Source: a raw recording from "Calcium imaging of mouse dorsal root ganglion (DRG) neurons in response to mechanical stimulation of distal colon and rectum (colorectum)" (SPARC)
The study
Mouse colorectum, spinal nerves and T12 to S1 dorsal root ganglia (DRGs) are kept alive ex vivo, still connected, at 32–34°C. The authors apply mechanical and chemical stimuli to the colorectum and image the ganglia, to characterise colorectal sensory neurons and map where they lie.

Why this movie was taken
It is one of many recordings made across ganglia, layers and stimuli; nobody chose it for what it shows, so it may be uneventful. It films the L2 DRG of a male mouse, 22.8 weeks, zymosan group (not explained in the record). VGLUT2 sensory neurons express GCaMP6f, brighter when calcium rises; only a small share of a ganglion's neurons serve the colon. The file name suggests graded colorectal distension (steps from 15 to 60 mmHg); onset times are not recorded. Top: widefield fluorescence, reduced in size. Bottom: same field, aligned, each spot's rise over baseline relative to its surroundings (black none, white 4%), lightly smoothed. It hides field-wide changes; focus shifts, movement or debris can light it up, and rings or crescents are probably dust. 175 frames, about 0 to 35 s (timed from this mouse's other recordings), one in 12 kept, so brief events can be missed. Scale not recorded.

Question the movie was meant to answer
Does fluorescence change in any individual L2 DRG neurons during the recording, and if so where and when?

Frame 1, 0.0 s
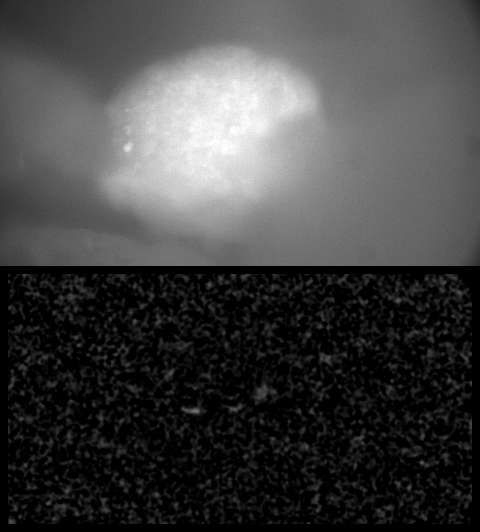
The L2 ganglion holds the cell bodies of sensory neurons whose axons run peripherally to the body and centrally to the spinal cord. In mice, thoracolumbar ganglia supply the colorectum mainly through lumbar splanchnic nerves, so probably only a few of these cells serve the gut. When distension stretches the colorectal wall, mechanosensitive endings fire; spikes that reach the soma open voltage-gated calcium channels, and GCaMP6f brightens within a fraction of a second, then fades more slowly. The experiment asks which somata respond as pressure climbs. Zymosan, in other studies, is used to irritate the colon and sensitise its afferents; that is probably its purpose here.

For now the ganglion appears quiet. Its packed VGLUT2 neurons give a mottled glow of resting GCaMP6f and tissue background, blurred together because widefield light collects from several depths. One soma near the ganglion's edge stands out, but the activity map shows no rise there, so its brightness reflects high indicator content, raised resting calcium or autofluorescence rather than a new response. Two thin streaks and a diffuse patch rise faintly within the ganglion; none has a clear soma shape, and slight movement or dust could explain them, so I would not yet call any neuron active.

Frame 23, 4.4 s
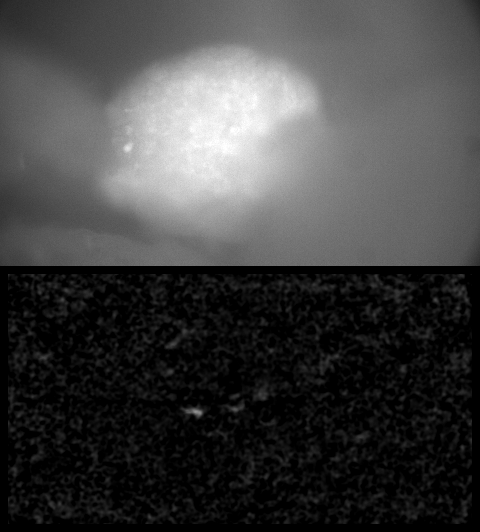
Two L2 neurons probably fire briefly in these four seconds, while most stay silent or fire too little to lift somatic GCaMP6f above the noise. Beside the bright edge soma a small compact spot appears at about 3.0 s, roughly 1 to 2% above baseline, and is gone within about 0.6 s. Deeper inside the ganglion, the end of one streak swells into a rounded spot at 4.2 to 4.4 s and reaches about 2%. A rise within 0.2 to 0.4 s suits calcium entering a soma with a few spikes, perhaps only one. The tissue does not shift measurably here, so displacement is an unlikely cause. A third flicker, a little further into the ganglion at 2.4 s, is too weak to count.

The streaks themselves stay in place as thin arcs and do not fade as a transient should, which favours dust edges. The diffuse patch also persists without growing; an out-of-focus neuron with steadily raised calcium remains possible.

With no sign yet of a stimulus, this firing may be spontaneous. The bright edge soma remains unchanged.

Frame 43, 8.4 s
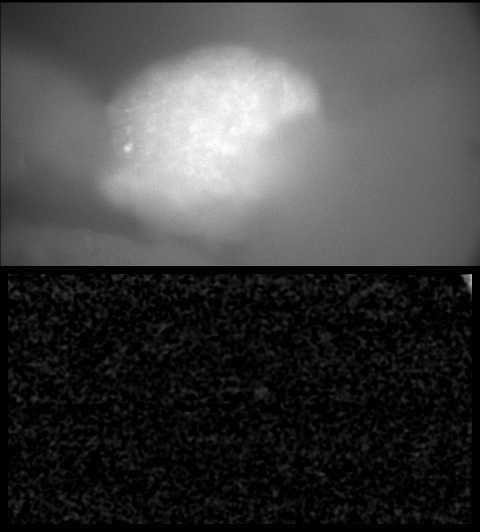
Two L2 neurons fire briefly in succession. A compact, soma-sized spot beside the bright edge soma, where a weak spot showed at 3.0 s, builds from about 5.2 s, peaks at 6.0 s, dims at 6.4 s and is nearly gone at 7.0 s. Deeper inside the ganglion, a softer spot shows faintly at 5.6 s, rises clearly at 6.8 to 7.0 s and fades to a trace by about 8.0 s. A quick rise with slower decay is what a few spikes would give: calcium enters the soma, then is pumped out and buffered. In a related preparation GCaMP6f resolved single spikes up to about 4 Hz [PMC6513768], so the smallest events could be one spike. The second soma's blur suggests that it lies deeper.

The ganglion begins to shift slightly at 6.8 s. The deeper cell's larger response coincides with this, so colonic stretch is possible, but the first cell had already fired; spontaneous firing or another target organ remain open.

The streaks fade as the tissue shifts, as dust would. The rounded swelling at the end of one streak at 4.4 s had faded within about 0.6 s while the streak stayed, so it was probably a separate neuron. The diffuse patch persists.

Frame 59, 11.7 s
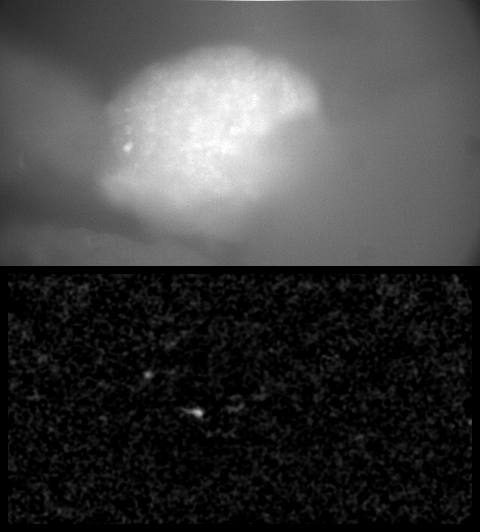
Several L2 neurons now fire in staggered sequence, the strongest activity so far. The cell beside the bright edge soma flares again, peaking at 9.5 s, with only a trace by 10.1 s. A second spot, slightly further into the ganglion, appears at 9.9 to 10.1 s and is gone by about 10.7 s. A third, deeper still, fires twice: it rises at 10.1 s, peaks at 10.3 to 10.5 s, subsides by 11.1 s and is brighter again at 11.7 s. It lies where the streak's end swelled at 4.4 s, so it is probably the same neuron firing again. A fourth, nearer the ganglion's margin, rises from 10.9 s and holds.

The brief spots suit one spike or a short burst. The fourth cell's hold suggests continued firing, with calcium entering faster than it is cleared.

The ganglion slips back at about 10.9 s, ending a slight displacement of about four seconds. That could be the mark of a first pressure step, yet the cells fire at different times within and after it, so common stretch does not explain the order. The third spot's sideways tail is the neighbouring dust edge, which does not flare and fade with it.

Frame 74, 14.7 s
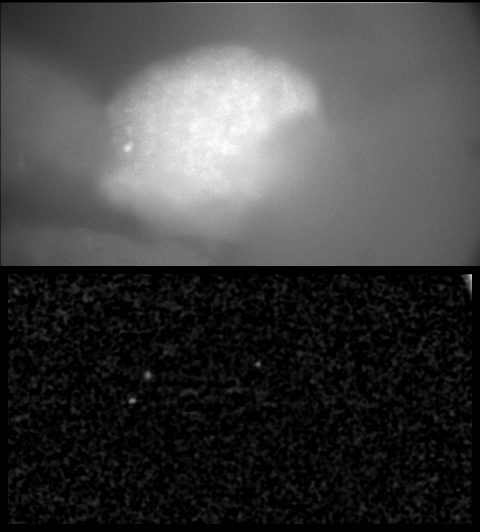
At least two L2 neurons near the ganglion's margin keep firing in bursts rather than settling into steady discharge. The fourth cell's calcium climbs to a peak at 12.7 s, fades by 13.7 s, is almost lost in the noise at 14.1 s and rises again at 14.7 s, so its earlier "hold" was one slow burst. The cell beside the bright edge soma flares at 12.7 s, decays over about a second and flares again at 14.5 s. A small new spot across the ganglion creeps up from about 13.3 s, is clear by 14.1 s and persists at 14.7 s, probably another neuron.

Repeated bursts could reflect ongoing colonic stretch, contractions of the gut wall or spontaneous firing. The two marginal cells brightening together hints at shared drive, though their rises had already begun before the tissue shifts again at about 12.9 s.

The third spot peaks at 11.9 s and falls back to its streak by about 12.7 s. That loss precedes the new shift and takes less than a second, so it fits a soma clearing calcium rather than displacement; only the streak and the diffuse patch then fade with the moving tissue.

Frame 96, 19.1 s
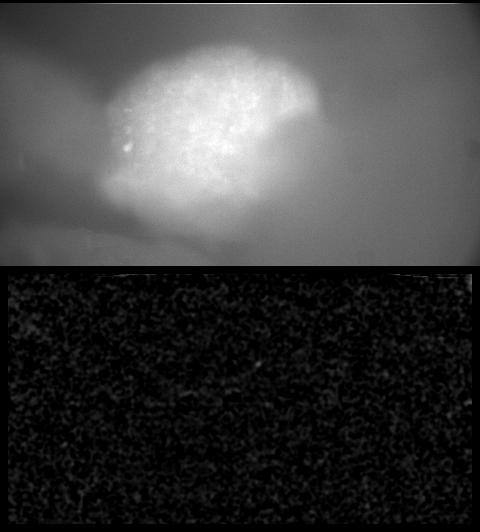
The three active L2 neurons go on firing in separate bursts, then fall nearly silent. The fourth cell's calcium peaks at about 15.9 s, fades by 16.9 s and is gone from about 17.5 s. The cell beside the bright edge soma decays by 15.9 s, then bursts again with a peak at 16.5 s. These mismatched rises weaken the shared drive I suggested earlier; each cell probably fires on its own schedule.

The neuron across the ganglion now looks more convincing: it peaks at about 15.9 s, dims to a trace at 16.9 to 17.3 s, rises again to 18.1 s and is faint at 19.1 s. Its compact spot stays in place through the shift that flips the streaks into opposite-facing crescents, which fits dust rather than neurons.

The ganglion was displaced from 12.9 to 17.1 s and moves again at 19.1 s. With the first shift at 6.8 s, the onsets are about six seconds apart, close to the 5 s pressure steps used in a related preparation [PMC6513768], so distension probably moves it. The marginal cells fall quiet as the second displacement ends, yet one began before it. The tissue then lies near its starting position until 18.9 s, so movement does not hide their signals.

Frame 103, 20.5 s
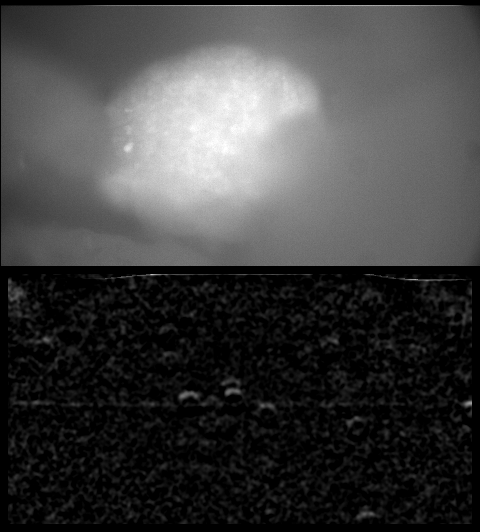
No L2 neuron starts a new calcium response here, and the burst in the neuron across the ganglion ends. Its compact spot is still visible at 19.3 s, barely traceable at 19.5 s and lost by 19.7 s, as expected when firing stops and the soma clears its calcium. The two marginal neurons stay silent, including the one beside the bright edge soma.

The ganglion keeps creeping in the direction it moved at 19.1 s. The paired arcs are not neurons: they share one orientation, appear together, hold their brightness without decay, and have matching partners outside the ganglion, where there are no somata. This is what fixed dust produces when the image is realigned.

This is the third displacement and the largest so far. Its regular timing favours a third distension step pulling on the attached nerves over bath flow or slow drift, though no pressure is recorded. If so, the step has recruited no visible afferent in its first 1.4 s: the responding endings may be absent from this ganglion and focal plane, or weak responses may be hidden.

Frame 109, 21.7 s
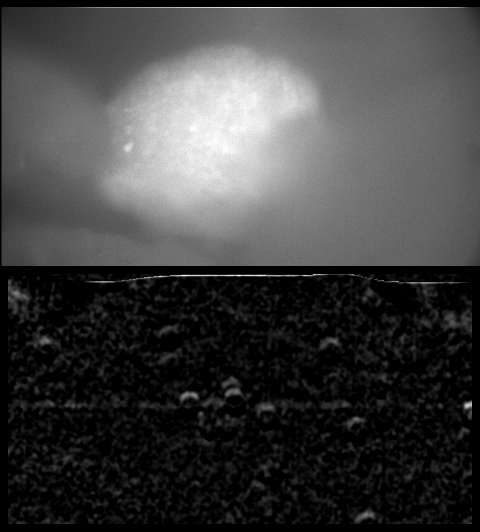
One L2 neuron in the middle of the ganglion probably fires briefly, while the two marginal cells and the one across the ganglion stay silent. A small, narrow spot emerges at 21.3 s, is clearest at 21.5 s and is already fainter at 21.7 s. It lies almost exactly where the third spot rose at 4.4, 10.5 and 11.9 s, and it has the same brief time course. Its slimness probably comes from the dark side of a neighbouring dust arc, which now covers part of this soma, so the identification is likely rather than certain. A rise and partial fall within 0.4 s suits one spike or a very short burst.

The silent somata have cleared the calcium from earlier bursts, and any new firing is too sparse to lift GCaMP6f above the noise.

The tissue is still creeping further in the same direction. That drift shows in the arcs, which sharpen together inside and outside the ganglion, as dust would and firing cells would not. If this is a third, held pressure step, it has still not evoked the sustained discharge expected of a colonic stretch afferent.

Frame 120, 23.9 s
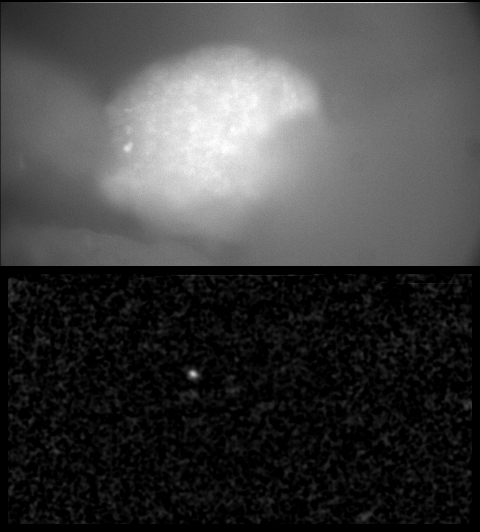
A sensory neuron well inside the L2 ganglion starts to fire, at the site of the soft, deep spot seen at 7.0 s, so it is almost certainly the same cell. Its soma shows a weak rise at 23.1 s, is a compact, rounded spot by 23.5 s and is clearly brighter at 23.9 s. Calcium that builds over several tenths of a second suggests several spikes, each adding calcium before the soma can clear it.

This is one of the firmest responses so far. The spot rises before the tissue slips back at 23.9 s, then stays in place and brightens while the arcs inside and outside the ganglion vanish together. That split supports the dust reading and makes displacement an unlikely cause.

The two marginal neurons stay silent even in this cleaner view. The brief mid-ganglion spot has not fired again.

The cell begins about four seconds into the third displacement, shortly before it ends. A stretch afferent would more often fire from the start of a step, and at the previous displacement, from 12.9 s, this cell was quiet, so spontaneous firing or input from another tissue fits at least as well as colonic drive.

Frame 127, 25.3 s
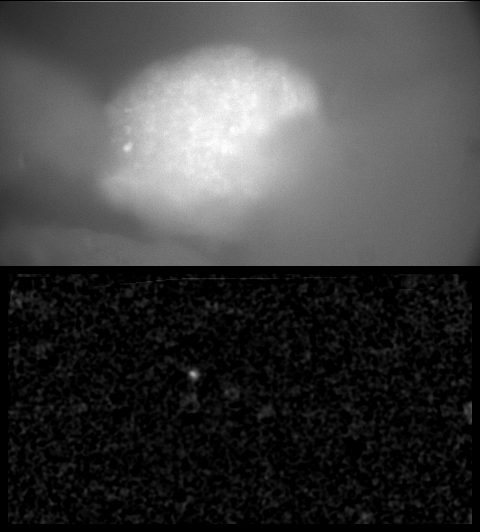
The active neuron well inside the L2 ganglion keeps firing for about a second, then appears to slow. Its somatic calcium stays high from 23.9 s and is brightest at about 24.5 s, some 4% above baseline. It is dimmer by 24.9 s but still clearly raised at 25.3 s. A single brief burst would probably have faded further by now, so this plateau suggests a longer train, with calcium entry roughly matching clearance. The partial decline fits a falling spike rate, or firing that has stopped while the soma slowly pumps out its calcium; the images cannot separate these.

The spot stays rounded and fixed while faint arcs return beneath it at 24.1 s and blur into patches at 25.3 s, so displacement remains an unlikely cause. No other neuron joins in, and the earlier bursting cells stay silent.

The ganglion is near its resting position through most of this time, so if the third displacement marked a distension step, the cell's calcium peaks after its release. That does not suit a slowly adapting afferent driven by held stretch. An after-discharge, spontaneous firing or input from another tissue are all possible.

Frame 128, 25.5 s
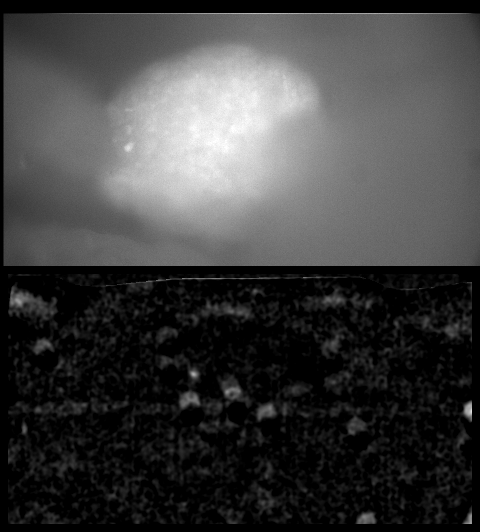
The ganglion is pulled sharply, by more than a soma's width within 0.2 s, while the neuron well inside it still holds raised calcium about two seconds after its response began. This is the fourth displacement, after those starting at 6.8, 12.9 and 19.1 s; each is larger than the last and they come about six seconds apart. A related preparation used 5 s distension steps of 15, 30, 45 and 60 mmHg [PMC6513768], so this jump probably marks the highest step, transmitted through the attached nerves. The pressure itself is not recorded.

The neuron's spot is compact and in place, close to its brightness at 25.3 s; it was firing before the jump, so the jump did not start it.

No other neuron convincingly joins in. The many patches that appear at once are not a recruited population: several are crescents or blocks with a dark partner on the same side, and matching ones lie outside the ganglion, as fixed dust would look after realignment. If the colon was stretched, no afferent response is visible yet, though the patches could hide a weak one.

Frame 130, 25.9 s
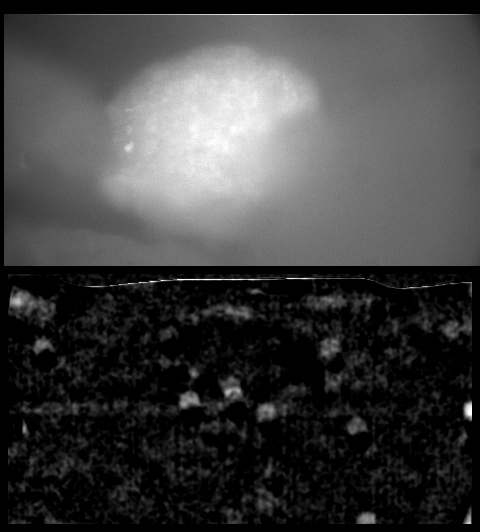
The neuron well inside the L2 ganglion goes on clearing calcium, with firing probably slow or stopped. Its compact spot dims at 25.7 and 25.9 s but still holds about half of its peak rise, about 2.8 s after the response began. The decline since 24.5 s is gradual, with no sudden break, so it fits pumping and buffering after a train that tapered off. Dark areas left by the tissue shift have deepened on both sides of the soma and make the spot look fainter and smaller than it is.

No other neuron joins in. The larger patches keep their places and dark partners without decaying, and one at the ganglion's far edge becomes rounder and brighter as its dark partner strengthens, which fits dust and continuing displacement rather than a new response.

The ganglion stays displaced and creeps slightly further rather than springing back. If a maintained distension step is pulling on the nerves, as the regular series suggests, it has evoked no visible afferent response within 0.4 s.

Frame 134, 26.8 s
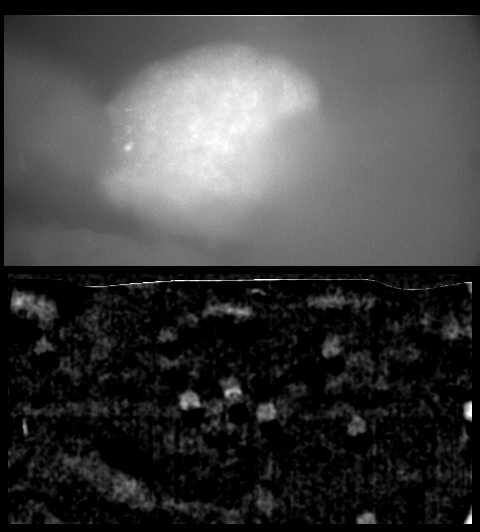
The neuron well inside the L2 ganglion goes on clearing its calcium, and no other neuron takes over. Its soma is weak at 26.1 s, a trace at 26.4 s and hard to tell from the background by 26.8 s, when perhaps a quarter of its peak rise remains, more than three seconds after the response began. This continued fade fits calcium being pumped out and buffered after firing stops. The spot fades in place while the dust patches around it do not, so displacement is less likely to explain the loss.

The new broad band is not a neuronal response. It emerges at 26.6 s and strengthens by 26.8 s along the dark groove beside the ganglion's lower margin, is many somata long, and grows as the adjacent margin darkens. The margin is probably moving toward the groove or changing focus, so light moves across the border. A maintained pull on the nerves could cause this.

The earlier bursting cells remain silent, and the dust-like patches persist without decaying. If the colon is being stretched, any afferent response is below detection here.

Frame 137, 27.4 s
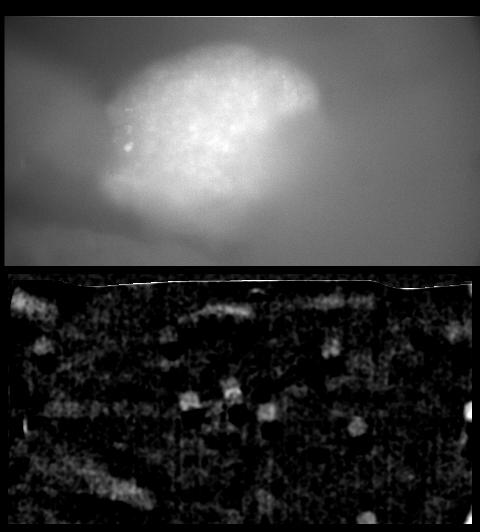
The L2 ganglion stays quiet: no neuron shows a convincing calcium rise in these 0.6 s. The neuron well inside it that fired from 23.5 s does not rekindle, and the three earlier bursting cells remain silent, so any spiking is too sparse to lift somatic GCaMP6f above the noise. A very faint spot just inside the lower margin, hinted at 27.2 s and slightly clearer at 27.4 s, is no stronger than nearby flicker and appears where the darkened margin is recovering, so I would not count it.

The tissue remains displaced. The band in the groove persists, while a bright arc along the upper margin lengthens above a darkened area. Light gained at both borders and lost just inside them suggests a slight focus change, perhaps from the ganglion moving in depth, more than simple sliding. A maintained gut stretch could pull it this way, but so could drift; neither has visibly recruited afferents.

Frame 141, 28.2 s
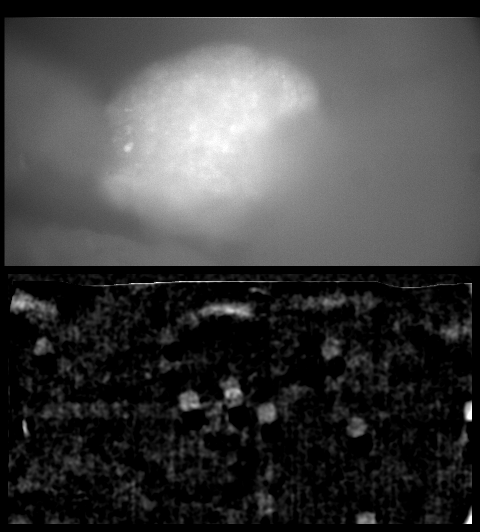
One L2 neuron probably fires briefly, the first candidate since the tissue jumped. A small compact spot appears at about 28.0 s and is clear at 28.2 s, exactly where the fourth cell burst earlier, nearer the margin; its rise of about 1 to 2% suits one spike or a short burst. Neither a patch nor a dark partner lies on it, though the displaced field is noisier, so I call it probable. The neuron that fired from 23.1 s has returned to baseline, and the cells beside the bright edge soma and across the ganglion stay silent. The faint spot just inside the lower margin fades by 27.8 s without growing, so I would drop it.

The tissue does move. The band along the groove weakens from 27.6 s and is essentially gone by 28.0 s, while the arc along the upper margin persists and sharpens. Because the two borders now part ways, a uniform focus change fits less well; a tilt, local deformation or a slide toward the upper margin is more likely. The dust-like patches keep their dark partners, so the ganglion has not returned.

A held distension step could pull it this way. A lone, brief event more than two seconds after the jump is not the sustained discharge such a step should evoke in a stretch afferent.

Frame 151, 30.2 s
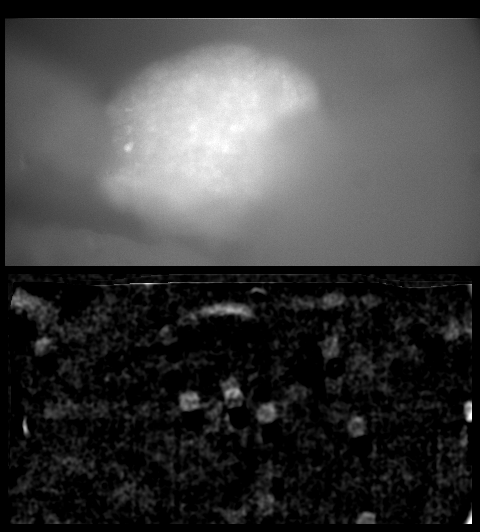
No L2 neuron starts a convincing response over these two seconds. The fourth cell's brief spot is gone by about 28.6 s, and the cell beside the bright edge soma, the one across the ganglion and the one that fired from 23.1 s all stay silent. Any remaining spiking is too sparse to lift somatic GCaMP6f above the noise. Two weak spots just inside the upper margin, on the side nearer the bright edge soma, are slightly clearer around 29.6 s, but dark patches accompany them and they do not last, so I would not count either.

The ganglion stays fully displaced throughout. Its slow creep stops at about 28.8 s, and it holds its furthest position through 30.2 s, about two soma diameters from rest. A jump, a creep to a plateau and a hold are what a maintained pull on the nerves by a distended gut wall would give.

If the colon is held at its highest pressure, sustained firing in its afferents here is absent, too weak or too deep to detect. Splanchnic colorectal cell bodies are described mainly from T10 to L1 [PMC12401814], so L2 may simply hold few of them.

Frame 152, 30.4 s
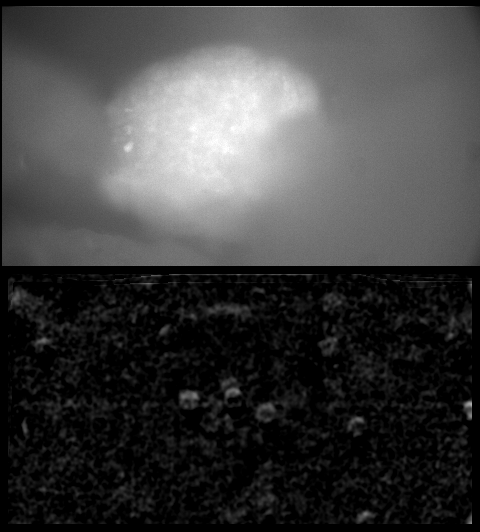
The L2 ganglion springs back toward its earlier position, and none of its neurons visibly respond as it does so. Within 0.2 s it covers about two thirds of the way: the arc along the upper margin fades to a trace, and the patches inside and outside the ganglion dim while their dark partners shrink. A reversal shared by tissue and empty background fits displaced dust and a moving border, not many somata clearing calcium at once.

One weak spot just inside the upper margin persists, but it narrows into a slanted sliver along the border, so I would still not count it. The bright edge soma and the previously active cells show no rise.

The ganglion shifted abruptly at 25.5 s, held for almost five seconds and is now going back quickly, which is a load applied and released rather than slow drift. It is the last and largest of four such displacements, so the end of the highest distension step is the likeliest cause. A bath or stage disturbance is less likely to be so regular, but the pressure was not recorded.

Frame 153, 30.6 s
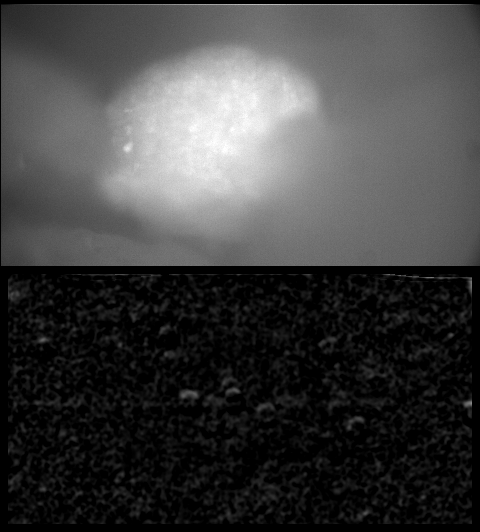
The L2 ganglion continues back toward its earlier position, still with no convincing calcium response in any neuron. The arc along the upper margin has gone, and the rounded patches inside and outside the ganglion thin together into crescents that keep one orientation, much like the arcs before the 25.5 s jump. Somata clearing calcium would dim as whole spots at their own rates, so this shared thinning again fits dust changing its offset from the tissue.

The sliver inside the upper margin has faded to a trace along with the border arc, so I would drop it. A very faint spot slightly deeper is hardly above the flicker and needs to persist before it counts. The bright edge soma and the earlier active cells stay silent.

Most of the return takes only about 0.4 s, which favours released tension over slow drift. If a distension step has just ended, no off-response is visible yet; a bath or stage disturbance remains possible.

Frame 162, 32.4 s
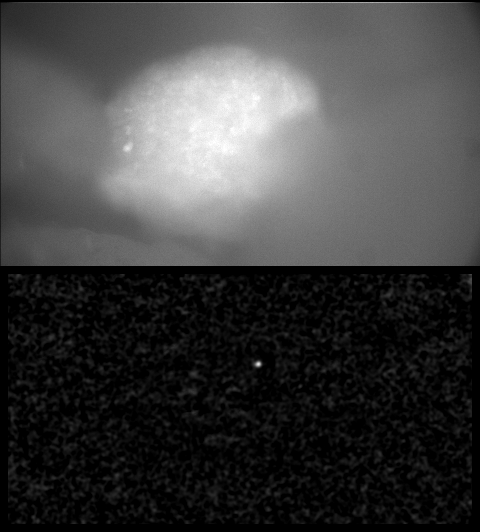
Two L2 neurons that fired before become active again within a second. The stronger is the neuron across the ganglion: its spot lies where the earlier bursts from 14.1 to 19.5 s lay. It is at background at 31.4 s, faint at 31.6 to 31.8 s, strong by 32.2 s and about 3.5% above baseline at 32.4 s. This build-up over about half a second suggests a spike train loading the soma with calcium faster than it can be cleared.

Slightly earlier, a weaker spot deeper in the ganglion rises from about 31.6 s, peaks at 31.8 s at 1 to 2% and is nearly gone by 32.4 s. It sits above a fading dust arc, but it coincides with the inner neuron that fired at 7.0 and 24.5 s, so it is probably a short burst of that cell.

Both spots are rounded and fixed while the arcs fade, so displacement is an unlikely cause. The ganglion has largely settled. Firing starts over a second after the quick return, late for a direct response to released stretch; spontaneous firing or another input is likelier.

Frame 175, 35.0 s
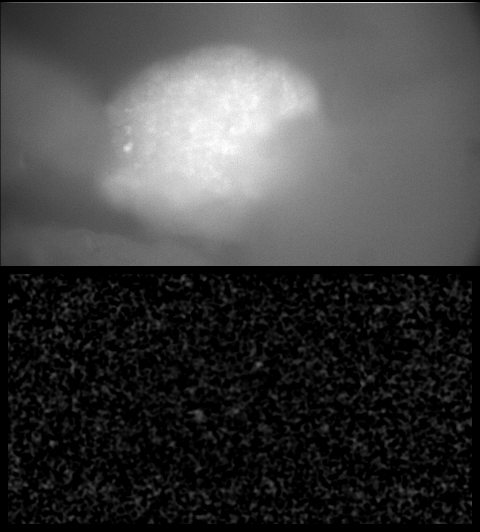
The neuron across the ganglion unloads its calcium slowly and is not finished when the recording ends. Its spot stays rounded and fixed, dips at 33.0 s, recovers a little at 33.4 s and then declines, with about 40% of its peak rise left at 35.0 s. The small second rise suggests renewed spiking before firing tapered off while pumps and buffers cleared the load.

Beside the bright edge soma, a weak spot at 32.8 and 33.2 s, gone by 33.8 s, is the earlier bursting neuron giving a small burst after some sixteen seconds of silence. In the middle of the ganglion, a softer spot appears at 33.8 s, fades by 34.6 s and returns at 35.0 s, though noise is higher then. It lies where the third spot rose at 4.4, 10.5 and 11.9 s, and its time course is equally brief. The tissue is now settled, so this is a neuron beside a dust edge rather than displacement.

The recording ends with sparse, staggered activity and no sign of a stimulus. Cells that fire like this both before and after the displacements are probably spontaneously active, or driven by something other than the distension steps.

